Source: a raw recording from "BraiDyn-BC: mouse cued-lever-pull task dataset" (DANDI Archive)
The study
Water-restricted, head-fixed mice learned over 15 sessions to pull a lever with the right forelimb within 1 s of a tone and hold it for water, during wide-field cortical imaging. The collection was made to relate cortex-wide activity to movement and to behavioural change during learning.

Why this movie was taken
One of many routine recordings, not chosen for its content; training day 11 (94 of 144 trials rewarded), awake male VGluT1-Cre::Ai162 mouse VG1-GC#60, 123 days old. GCaMP6s in excitatory neurons reports population calcium through intact skull, not single cells. Olfactory bulbs top, visual cortex bottom, left hemisphere left. Left panel: blue-excited fluorescence, fixed contrast. Right: blue minus violet dF/F against each pixel's 25th percentile in the clip, -4.1% (black) to +14.6% (white); some blood-flow signal remains on vessels. Clip 0-59.4 s, 199 frames, 0.3 s each (9 raw frames averaged), so faster events blur. Scale unknown. Tones (0.2 s): 3.8 s (pull too short, no water), 32.8 and 47.5 s (successful). Water: 33.1, 47.9 s. Main lever pulls: 4.0-5.3, 10.2-11.3, 33.0-35.1, 47.8-49.5, 53.3-55.5, 55.9-57.4 s; shorter pulls between. Licks: 4.0-4.9, 33.2-34.3, 37.5-38.0, 41.5, 47.7-48.7, 52.8-55.0 s.

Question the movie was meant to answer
Where and when does dorsal cortical activity change, if at all, around tones, pulls, licks, water and other body movement?

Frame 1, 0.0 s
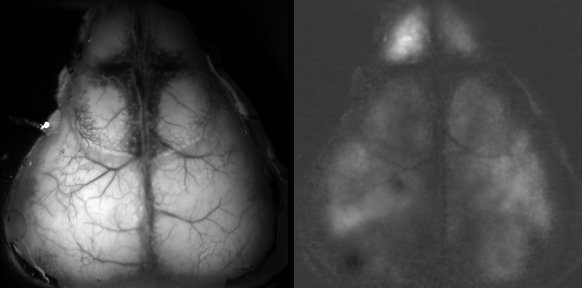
The dorsal cortex of an awake mouse is engaged before any tone, in a patchy pattern rather than uniformly. GCaMP6s sits in VGluT1-expressing excitatory neurons, and calcium entering as they fire raises its fluorescence; each patch pools many cell bodies, dendrites and axons, and the slow indicator outlasts the spikes. From front to back lie the olfactory bulbs, frontal motor areas, somatosensory cortex and visual cortex, with retrosplenial cortex along the midline; surface veins and the sagittal sinus absorb light. In mice generally, motor cortex and the forelimb somatosensory area opposite the moving limb take part in reaching and pulling, so the left hemisphere is of special interest here, although whisking, licking and posture usually recruit both sides.

The bulbs are most active relative to their own low level in the clip, probably reflecting sniffing or odour input. The left looks far stronger, but processing damps the dimmer right bulb; in the uncorrected fluorescence the rises are about 12% and 8.5%. Lateral somatosensory cortex is raised on both sides, with a left-hemisphere band running from its posterolateral edge toward the midline, which may reflect whisker or body movement. Frontal cortex is only mildly raised, midline cortex is near baseline, and right visual cortex exceeds the left. The first tone, 3.8 s away, will test whether this spontaneous pattern changes with the task.

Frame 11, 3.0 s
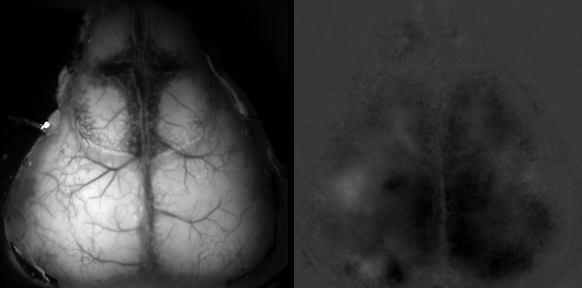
The dorsal cortex is settling into a quieter state before the tone, but its regions let go at different times. Frontal and much of somatosensory cortex drop within 0.6 s, while small patches in posterior visual cortex rise on both sides and persist until about 2.1 s. The olfactory bulbs stay active through 0.9 s, then fall to near baseline by 2.1 s, the left outlasting the right. This staggered decline argues against a single brain-wide light or motion artefact; probably an earlier bout of sniffing or movement has ended, and GCaMP6s is unbinding calcium as firing slows.

By 3.0 s retrosplenial and medial parietal cortex, and most of right visual cortex, lie below their own low baseline, whereas a left lateral somatosensory patch, perhaps whisker-related, stays raised. Reduced excitatory firing is the likely cause, though imperfectly corrected blood-volume changes could deepen the dip. No tone, water, listed lick or main pull explains this; it is spontaneous fluctuation that any tone response must be judged against.

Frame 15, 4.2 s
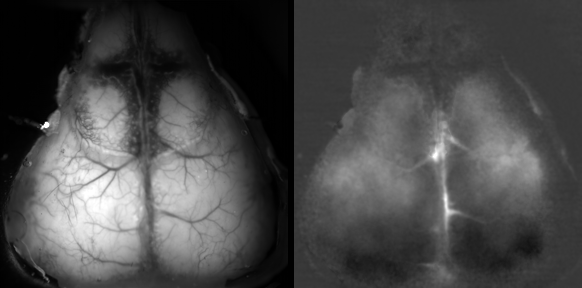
Frontal and somatosensory cortex switch on together in both hemispheres as the mouse responds to the tone at 3.8 s, and its pull and licking begin at about 4.0 s. GCaMP6s is clearly raised at 3.9 s and stronger at 4.2 s, mainly in lateral somatosensory cortex and spreading through frontal motor areas. The right lateral side is at least as strong as the left, so forelimb drive alone is unlikely to explain it; licking, whisking, posture and arousal probably contribute. With 0.3 s averaging, the tone and movement cannot be separated, and weak right frontal and lateral patches were already emerging by 3.3-3.6 s.

Posterior visual cortex stays below baseline, its dips having sharpened by 3.6 s, so activation is regional. The sagittal sinus and its tributary veins jump within one frame, too abruptly for ordinary neurovascular coupling. The vessel pattern itself does not move sideways measurably in the stabilised recording, so the animal's movement probably shifted venous blood, or the brain in depth, and that vessel signal should not be read as neuronal firing.

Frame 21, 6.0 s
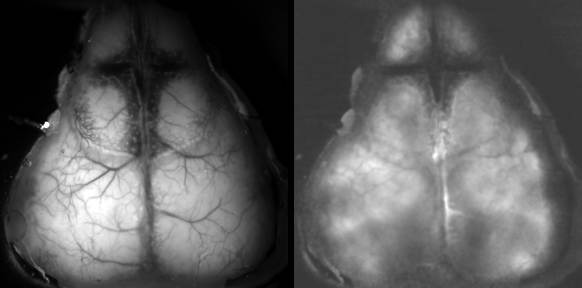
The cortex passes from a pull-related pattern to a broader state after the failed pull. Through 5.1 s, GCaMP6s strengthens in frontolateral motor and lateral somatosensory cortex of both hemispheres, while parasagittal frontal cortex lags and visual and retrosplenial cortex stay low. By 5.1 s the left frontolateral and anterior somatosensory patches outshine the right. This late left bias fits right-forelimb drive and feedback added to a bilateral component, although licking ended only at 4.9 s and the indicator lags.

After the lever pull ends at 5.3 s, left frontal activity declines, yet somatosensory cortex stays raised. Visual cortex climbs from below baseline to above it between 5.4 and 6.0 s, and both bulbs rise, the left having dipped at 4.8-5.1 s. These rises are under way by 5.7 s, before a short lick-free pull begins at 6.0 s, so that pull did not start them; sniffing, whisking or arousal after the missing reward is a guess. The short pull does coincide with renewed anterior somatosensory activity, left more strongly, and with a rebound of the sinus signal, while lateral frontal cortex stays well below its earlier level.

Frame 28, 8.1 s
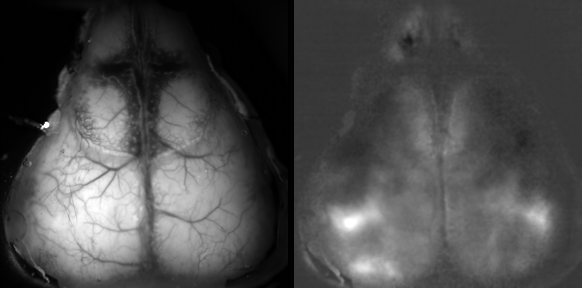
Activity in the dorsal cortex shifts backward as the pull-related state winds down. Frontolateral motor and anterior somatosensory cortex decline through 6.6-7.2 s, and the frontolateral part sits near or slightly below its own low baseline by 7.8-8.1 s. Meanwhile GCaMP6s intensifies in paired posterolateral patches, near the border between whisker somatosensory and higher visual cortex, and in posterior visual cortex, peaking at about 7.2-7.5 s, when the left patches reach the top of the display range. Indicator decay alone cannot produce that rise, so excitatory neurons there were probably newly recruited. The right patch fades sooner, leaving a left bias at 8.1 s.

Medial frontal strips beside the midline outlast lateral frontal cortex, and retrosplenial cortex rises modestly by 7.2 s before fading. The bulbs hold until about 7.5 s, then drop quickly, the left showing a focal dip. No tone, water or lick falls here, but a short pull at 6.0-6.4 s ends about a second before the posterior peak. Its release could therefore contribute, as could whisking or a spontaneous event. The sinus signal is largely gone by 7.2 s.

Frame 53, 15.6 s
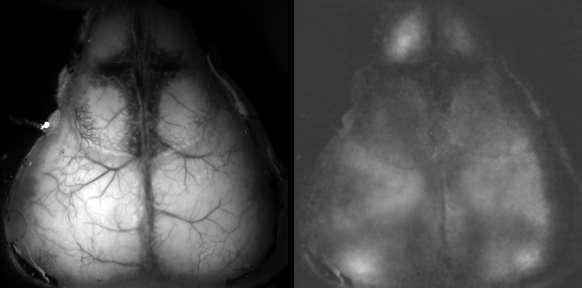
The cortex repeats its front-to-back sequence around an uncued pull, so neither tone nor licking is needed to recruit both hemispheres. The earlier posterior patches fade to about half or less by 9.3 s, when the bulbs have already risen again. At 10.5 s, just after the lever moves, GCaMP6s is raised through frontal motor and somatosensory cortex on both sides. The stronger left somatosensory signal fits right-forelimb drive and feedback, while posture, whisking or arousal may explain the bilateral part. Frontolateral cortex reaches less than half its level in the first trial, which suggests that licking supplied much of that earlier activity. Medial visual and retrosplenial cortex stay low.

By 12.0 s, after release, frontolateral cortex has quieted, but the medial somatosensory bands and posterolateral patches remain strong and the bulbs are brighter. This recurrence makes a post-movement state, perhaps with whisking and sniffing, more likely than a chance event at 7-8 s. Most regions are near or below baseline by 14.4 s, except weak paired frontal patches about 0.7 s before the next movement; preparation is possible. A brief lick-free pull at 15.1 s then comes with paired medial somatosensory foci, left stronger, and by 15.6 s somatosensory cortex, lateral visual cortex and the bulbs are active while frontolateral cortex stays weak.

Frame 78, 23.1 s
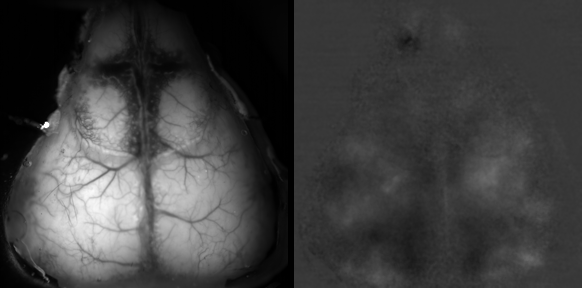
Two short, lick-free pulls each recruit somatosensory cortex, and the cortex swings into an opposing state between them. With the 16.7-17.2 s pull, somatosensory cortex reactivates, and by about 17.4 s angled posterior bands stand out in both hemispheres, forming a ring around a weaker patch on the right. Anterior somatosensory cortex is stronger on the right, the side of the pulling limb (about 9% against 5%), so forelimb drive alone does not set the balance; posture, whisking or the other paws could. Frontolateral cortex stays near baseline, unlike in the licking trial. By 19.2 s most cortex is quiet.

At 20.7 s, retrosplenial strips and paired visual patches are raised while right posterior somatosensory cortex is below baseline. The strips extend beyond the sinus, favouring neuronal activity over vessel signal; in other mouse studies, retrosplenial and somatomotor networks often oppose each other. This reverses with the 21.3-21.7 s pull: the sinus signal jumps at 21.3 s, and by 21.9 s somatosensory cortex is active bilaterally, again slightly more on the right, with a weaker frontal rise. Only weak, mainly right somatosensory activity remains at 23.1 s.

The bulbs drop below baseline by 19.2 s and only return to it at the 21.9 s activation, so sniffing or odour drive is separable from cortical recruitment.

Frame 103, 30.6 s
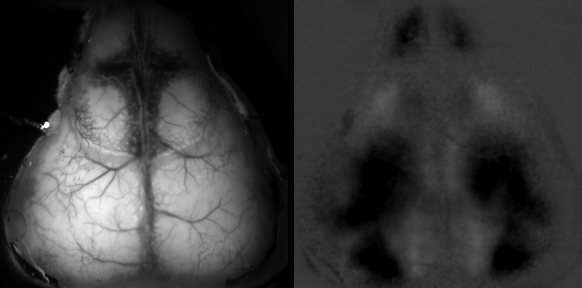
The dorsal cortex swings between visual bursts, brief pull-related activations and silence, ending in its deepest somatosensory quieting so far. Visual cortex bursts on both sides at 24.6 s, and by 25.2 s its posterior patches are below baseline. A lick-free pull at 25.3-25.6 s then comes with somatosensory activation on both sides, even at first and stronger on the right by 26.1-26.4 s, while frontolateral cortex stays near baseline and the bulbs rise. Most cortex drops by 27.0 s. Visual cortex bursts again at 27.6 s, just before a pull at 27.9-28.2 s, and a weak, broad rise including midline areas follows before most cortex sinks. The bursts precede the pulls by 0.3-0.7 s, so arousal or preparation is possible, but two cases cannot show it.

At 30.6 s, GCaMP6s falls to the display floor in paired somatosensory and posterior visual areas, and the bulbs drop too. Retrosplenial and medial visual strips and anterolateral frontal patches stay mildly raised, so this is not uniform dimming. Less whisking, sniffing and tonic excitatory firing during stillness is the likely cause; the load sensor reads little movement then. The fall of about 1-4% is present before blood correction, which deepens it only in somatosensory cortex, so a blood-volume rise is an unlikely cause. The frontal patches might reflect preparation, since similar ones preceded the 15.1 s pull, but the tone is 2.2 s away.

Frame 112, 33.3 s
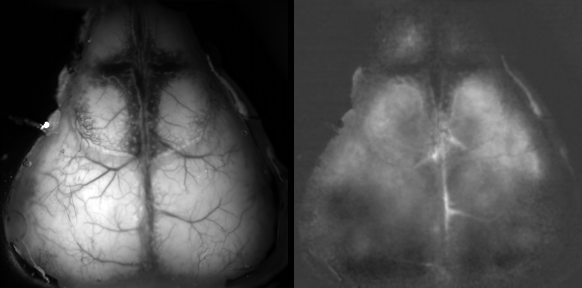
The cortex leaves its quiet state through a spontaneous posterior burst, then switches to the task pattern. By 31.2 s GCaMP6s surges in visual cortex within one frame, much more on the left, with weaker rises in right lateral visual and retrosplenial cortex, while somatosensory cortex stays at the display floor. It resembles the bursts at 24.6 and 27.6 s, but no pull follows until the tone, so a tight link to pulling looks less likely. The load sensor reads little movement; synchronous firing during stillness is a guess. As the burst fades by 31.8 s, frontolateral patches strengthen, then spread thinly by 32.4 s as somatosensory cortex recovers. The left bulb also rises, so this reset precedes the 32.8 s tone, perhaps with sniffing or movement. Because the patches weaken before the tone rather than building, sustained preparation looks less likely.

At 33.0 s the sinus signal jumps as the pull begins, but cortex rises only modestly. By 33.3 s, after water and the first licks, frontal and lateral somatosensory cortex activate bilaterally, with the somatosensory part strongest on the right, while posterior visual cortex stays low. This repeats the first trial's early pattern and again argues against forelimb drive alone; tone, pull, licking and reward overlap too closely to separate.

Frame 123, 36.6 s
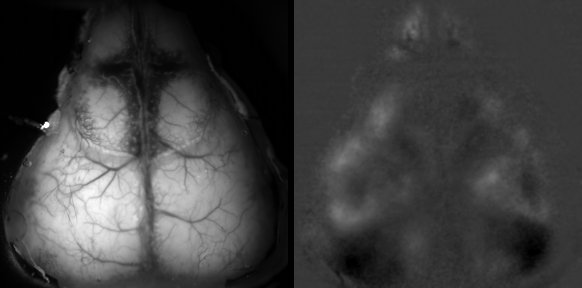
The mouse's rewarded pull moves from broad recruitment to a holding phase with only a medial left bias, then release. By 33.9 s GCaMP6s is strongly raised in frontal motor and somatosensory cortex on both sides. At 34.5-34.8 s left medial somatosensory cortex exceeds the right (about 9-10% against 7%), while the anterior focus that outshone the right in the failed pull stays almost even between sides; medial frontal and retrosplenial cortex stay lower. Licking ended at 34.3 s but the lever was held until 35.1 s, so limb or postural feedback probably sustains this, although the case for right-forelimb drive is weaker than in the first pull.

After release, most somatomotor activity fades within about 1.5 s, leaving lateral frontal and somatosensory rims and a right somatosensory patch at 36.6 s. The bulbs, dim at 33.9 s, brighten by 35.4-36.0 s, perhaps with sniffing. Posterolateral visual cortex, briefly raised in patches, sinks to the display floor bilaterally, even as its somatosensory border remains active at 36.0 s. The dip is nearly as deep, 3-4%, before blood correction, so locally reduced firing is likelier than a correction error. The unrewarded pull was followed by a visual rise instead, but posterior visual dips at 25.5 and 30.6 s came without water, so reward is not required.

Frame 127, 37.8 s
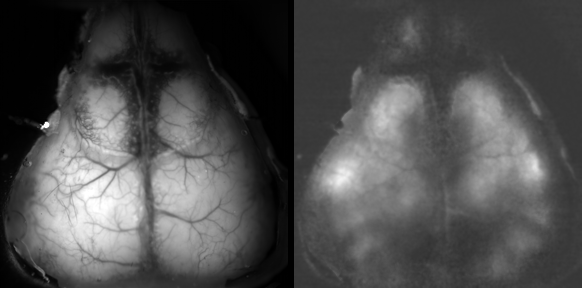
A lick bout and a short pull, both starting at 37.5 s, recruit frontal and somatosensory cortex in both hemispheres without a tone or water. Through 36.9-37.2 s the post-pull remnants fade and the posterolateral visual dips largely recover. At 37.5 s GCaMP6s rises across both frontal lobes and lateral somatosensory cortex, and it strengthens by 37.8 s. The brightest spots are paired lateral patches, plausibly mouth and face somatosensory cortex, with frontal motor areas probably driving tongue and jaw; in other mice, tongue-jaw motor cortex encodes licking direction [PMC6859494]. The short lick-free pulls between 15 and 28 s raised frontolateral cortex to no more than about 2% and these patches to about 4%, against about 8% and 10% here, so licking rather than the lever probably supplies most of this. The near symmetry suits a midline action, though whisking or arousal could contribute.

Midline cortex stays near baseline, while posterolateral visual patches rise modestly by 37.8 s. The sinus and its tributaries flash at 37.5 s, then fade as cortex brightens, supporting separate vascular and neuronal sources. Tissue edges outside the brain brighten too, so movement adds some signal, but it cannot easily explain the regional pattern.

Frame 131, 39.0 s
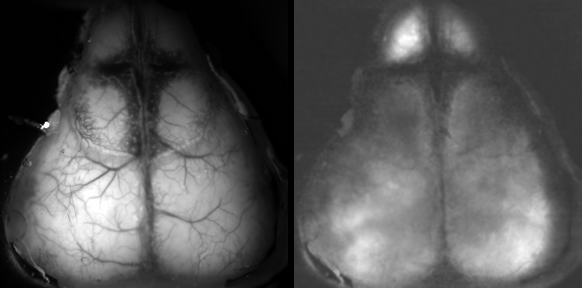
The cortex hands activity from its front to its back once licking stops and the lever is released, repeating the sequence seen after the failed and uncued pulls. The paired mouth-and-face patches are already weakening by 38.1 s and much reduced by 38.4 s, and the frontal lobes fade with them. This timing fits the lick bout, which ended at 38.0 s, although the short pull ended only 0.2 s later.

GCaMP6s meanwhile rises from 38.4 s in both olfactory bulbs, about equally once the damping of the dimmer right bulb is allowed for. By 39.0 s it is high in posterolateral somatosensory and lateral visual cortex, and retrosplenial cortex and medial frontal strips lift modestly. These are new rises, so excitatory neurons there were probably recruited as orofacial drive ended, perhaps by sniffing, whisking or arousal. Lever release falls at nearly the same moment and could also trigger the shift.

The posterior sinus brightens again at 38.1-38.4 s and is dark by 38.7 s, before the visual rise peaks, so vessel signal does not explain that rise.

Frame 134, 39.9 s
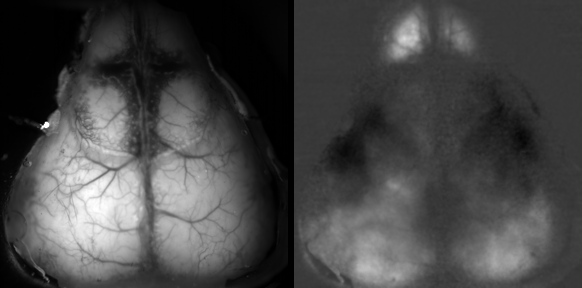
The front of the cortex falls silent while visual cortex and the olfactory bulbs stay engaged, completing the backward shift that followed licking. From 39.3 s, GCaMP6s sinks in frontolateral and lateral somatosensory cortex on both sides. By 39.6-39.9 s, paired patches lie about 3% below their own low baseline, in front of the mouth-and-face patches near the lateral border between frontal and somatosensory cortex; the face patches themselves have only returned to baseline. The dip is almost as deep before blood correction, so over-correction is unlikely to have made it. Excitatory firing there has probably dropped after the lick bout, and local inhibition could contribute.

Retrosplenial cortex and the medial frontal strips fade to near baseline by 39.9 s. Posterior visual cortex declines more gradually and remains raised on both sides, as does a small left medial parietal or somatosensory focus. The bulbs lose only about a quarter of their signal, so olfactory drive, perhaps sniffing, persists without frontal recruitment. No tone, water, lick or pull falls here.

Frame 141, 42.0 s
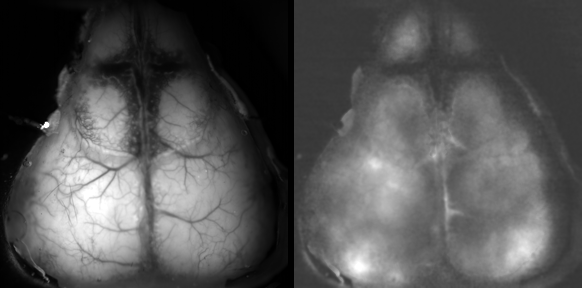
The cortex leaves a brief lull for a broad, two-sided activation around a short pull at 41.3-41.9 s with a single lick at 41.5 s. Through 40.8 s, the visual and olfactory-bulb activity left over from the earlier lick bout fades, and the lateral somatosensory dips shrink. By 41.4 s, GCaMP6s is raised across frontal and somatosensory cortex, and it strengthens through 42.0 s. With 0.3 s averaging, pull and lick cannot be separated at this onset.

Unlike the 37.5 s bout, the mouth-and-face patches do not dominate. Activity is highest in paired posterolateral visual patches, parts of which had dipped below baseline at 40.8 s, and in two left somatosensory foci, while retrosplenial cortex stays lower. The stronger focus lies where the left anterior patch outshone the right in the failed pull, and it again clearly exceeds the right side (about 12% against 7%), which supports right-forelimb drive and feedback. Licking alone therefore looks insufficient; whole-body movement, whisking or arousal probably adds the bilateral part.

The sinus and its tributaries brighten along with cortex and keep rising, so the vascular-neuronal timing separation noted at 37.8 s does not hold generally. Tissue edges brighten too, favouring movement.

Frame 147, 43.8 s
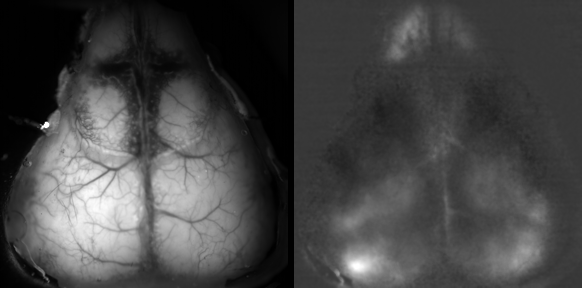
The cortex withdraws from the broad activation front first, leaving posterior areas and the olfactory bulbs engaged even through another short lick-free pull at 42.5-42.8 s. Frontal motor cortex fades from 42.3 s, and by 43.5-43.8 s it lies 1-2% below its own low baseline on both sides. This shallow dip is present before blood correction but deepened by it at 43.8 s, so it is weaker evidence for reduced firing than the dip at 39.9 s.

The two left somatosensory foci, perhaps limb-related, do not rebound with the second pull and fade by about 43.2 s. An angled band behind them outlasts them, while the right side shows a ring around a weaker centre, repeating the 17-18 s pattern. The left posterolateral visual patch strengthens to the display ceiling and stays there at 42.6-43.2 s, so its persistence is not just slow GCaMP6s decay. The bulbs peak around 42.3-42.9 s, about equally before correction. Continued whisking or sniffing could sustain this state.

The sinus signal dips at 42.3 s and rebounds with the pull at 42.6 s while frontal cortex keeps falling, again separating vessel signal from regional activity.

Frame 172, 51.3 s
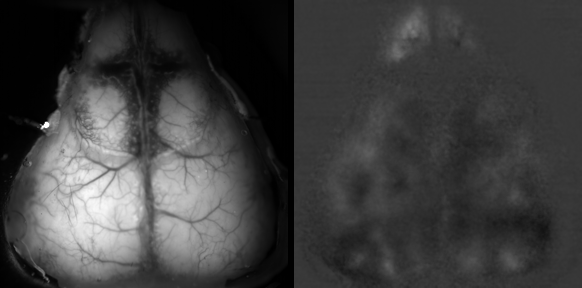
The cortex falls into a quiet but lopsided state, then the second rewarded pull recruits both hemispheres. By 45.0 s GCaMP6s drops sharply in the bulbs, most in the left, probably as sniffing or odour drive ends. At 46.2 s right posterolateral cortex is at the display floor while left visual cortex stays raised, so a shared arousal or blood-volume change alone cannot explain it. At 47.4 s, around the tone, frontal cortex lies slightly below baseline, further weakening the case for sustained preparation.

By 48.3-49.2 s, during the hold and beyond the end of licking, frontal and somatosensory cortex are active bilaterally, with a left anterior somatosensory focus (about 10% against 7-8% on the right) consistent with right-forelimb feedback. Medial frontal and retrosplenial cortex stay lower. Somatosensory activity outlasts release, nearly symmetric at 50.1 s as the bulbs brighten, then collapses by 51.3 s. Posterolateral visual cortex dips again on both sides, but only to about -2%, roughly half of it added by blood correction. That is much shallower than after the first reward, and earlier posterior dips came without water, so it lends little support to a reward link.

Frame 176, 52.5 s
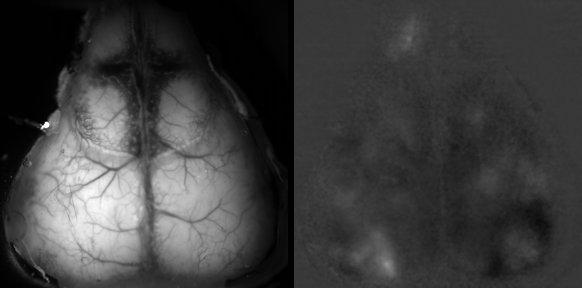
The cortex stays mostly quiet between the rewarded pull and the next licking bout, but its visual areas split into opposite left and right states. The shared posterolateral dip largely recovers on the left by 52.2 s, where GCaMP6s climbs steadily in a posterior visual patch. On the right it persists and sharpens around a less depressed centre as the paired posterior foci there fade. Excitatory firing has probably risen on one side and fallen on the other; unequal visual input or spontaneous activity are guesses. The same lopsided pattern at 46.2 s came long after water, so the right dip at least is not reward-specific. Imperfect blood correction could still deepen it.

The right bulb drops to near or below baseline by 51.6-51.9 s while the left stays raised, so shared sniffing alone cannot explain the left signal. Frontal cortex remains near or below baseline, apart from a faint right spot, and a weak right somatosensory focus emerges by 52.5 s. Licking begins at 52.8 s, so widespread frontal preparation is not evident.

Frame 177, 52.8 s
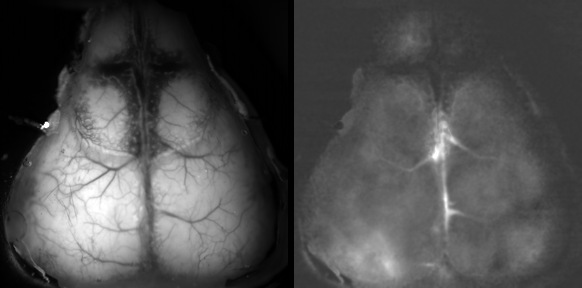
The cortex leaves its quiet, lopsided state within one 0.3 s frame as licking begins, about 0.5 s before the next recorded pull. GCaMP6s rises by about 3% and almost evenly across frontal and somatosensory cortex in both hemispheres. The paired mouth-and-face patches do not yet stand out, so orofacial drive alone does not explain the pattern; a wider movement or arousal shift probably contributes.

Visual cortex changes most. The left posterior patch surges by about 7%, and right posterolateral cortex goes from below baseline to slightly above it, a rise of about 4-6%. Both exceed the shared rise, so excitatory firing there has probably increased on the two sides, but the left remains far stronger and the asymmetry persists. The fast left surge resembles the burst at 31.2 s, though here it comes with licking. The bulbs change little.

The sagittal sinus and its tributaries flash while tissue edges brighten, so movement or shifted venous blood probably adds to the uniform part. The flash precedes the recorded pull, so lever movement is not required.

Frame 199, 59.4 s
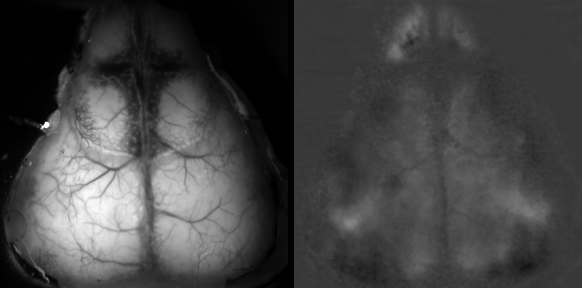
The cortex responds differently to two uncued pulls, then quiets from front to back. Before and during the first, with licking, left visual cortex stays in its burst until about 53.4 s and then fades, while GCaMP6s rises in frontal and somatosensory cortex bilaterally; by 54.9 s the left anterior somatosensory focus dominates (about 14% against 10%), again fitting right-forelimb feedback. Near the end of the second, lick-free pull at 57.3 s, frontolateral cortex is low while paired medial somatosensory areas are intense, slightly more on the left. Lever holding therefore need not keep frontolateral cortex active; licking probably contributed earlier. The medial areas, perhaps hindlimb and trunk cortex, suggest bracing or postural movement, and the load sensor supports this: over 56-58 s it reads about three times the session average, the highest of the clip.

After release, these areas fade while posterolateral patches persist, strongest on the left at 58.2 s, and medial frontal strips outlast lateral frontal cortex. The bulbs brighten through 56-58 s, then drop, perhaps with sniffing. The distinct sinus signal is gone by 58.2 s.

At 59.4 s, posterolateral visual cortex dips slightly on both sides, by about 1.5-2%, without water, so such dips are not specific to reward; nearly half of the depth is added by blood correction.

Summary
Excitatory neurons of the mouse dorsal cortex work as shifting regional networks, and GCaMP6s reports their pooled firing with a lag. Before the first tone the cortex quiets unevenly (0-3 s). Nearly every recorded pull, including short lick-free ones near 15, 17, 21, 25 and 28 s, comes with somatosensory activation on both sides. Frontolateral motor cortex joins strongly only when the mouse also licks (near 4, 33, 37.5, 41.5, 48 and 53 s: peaks of about 5-9%, against 3.4% or less in lick-free pulls that begin from a quiet state). Paired lateral patches, probably mouth and face cortex, are brightest with the 37.5 s lick bout. A left anterior somatosensory bias in several pulls (5.1, 42.0, 48.3-49.2, 54.9 s) fits right-forelimb drive and feedback, but the first rewarded pull is nearly even and several short pulls are right-biased (17.4, 21.9, 26.1 s). Afterwards activity often moves backward: frontal cortex fades while posterolateral patches and olfactory bulbs stay active or rise (6-8, 12, 38-40, 42-44, 57-58 s). Visual cortex also bursts briefly (24.6, 27.6, 31.2 s), the last during the deepest somatosensory quieting, when little body movement was recorded. Whisking, sniffing and arousal are plausible drivers but were not reported; body load was, only as 2 s means, and somatosensory activity follows it (r about 0.8).

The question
Partly answered. Activity changes around pulls and licks, as bilateral somatosensory rises with most pulls and added frontolateral rises with licking. The 10 s pull shows that neither tone nor licking is required for bilateral recruitment; the 37.5 s lick bout coincided with a short pull, so it does not isolate licking. The left bias during some long holds supports a forelimb component. Tone and water responses cannot be isolated, because they fall within about 0.3 s of pulling or licking, and frontal preparation is inconsistent. Most swings at 15-28 s match short pulls; the 31.2 s burst has no recorded event. Three tones and two rewards are too few, and vessel signal adds movement artefact.

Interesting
1. Frontolateral cortex follows licking more closely than lever pulling, and quiets before posterior cortex afterwards. Another session of this mouse (day 15) shows the same lick dependence, but a long resting pull with vigorous movement and no detected licks also raised it, so licking is not the only driver. Confidence is moderate. Separate the two with lick-only and pull-only trials and face video.

2. Visual cortex bursts and dips without any visual cue. Similar brief bursts appear in a resting recording of this mouse without licks or tones, so the task is not needed. Dips occur before and between trials (3.9, 25.5, 30.6 s) as well as after reward, so reward is not required; the 36.6 s dip is nearly as deep before blood correction, whereas those at 51.3 and 59.4 s are shallow and partly correction. Synchronous firing, local inhibition or changing visual input could explain them. Confidence in a neuronal cause is moderate for the bursts and the 36.6 s dip, low for the shallow dips. Test with electrodes, eye video and darkness.

3. Olfactory bulb activity separates from cortical recruitment: no higher than baseline during the 21.9 s activation, high after several movements. Most of the apparent left bias comes from damping of the dimmer right bulb, though true asymmetries remain (51.9 s). It may track sniffing. Confidence is moderate for the separation, low for sniffing. Record respiration, then occlude each nostril in turn.

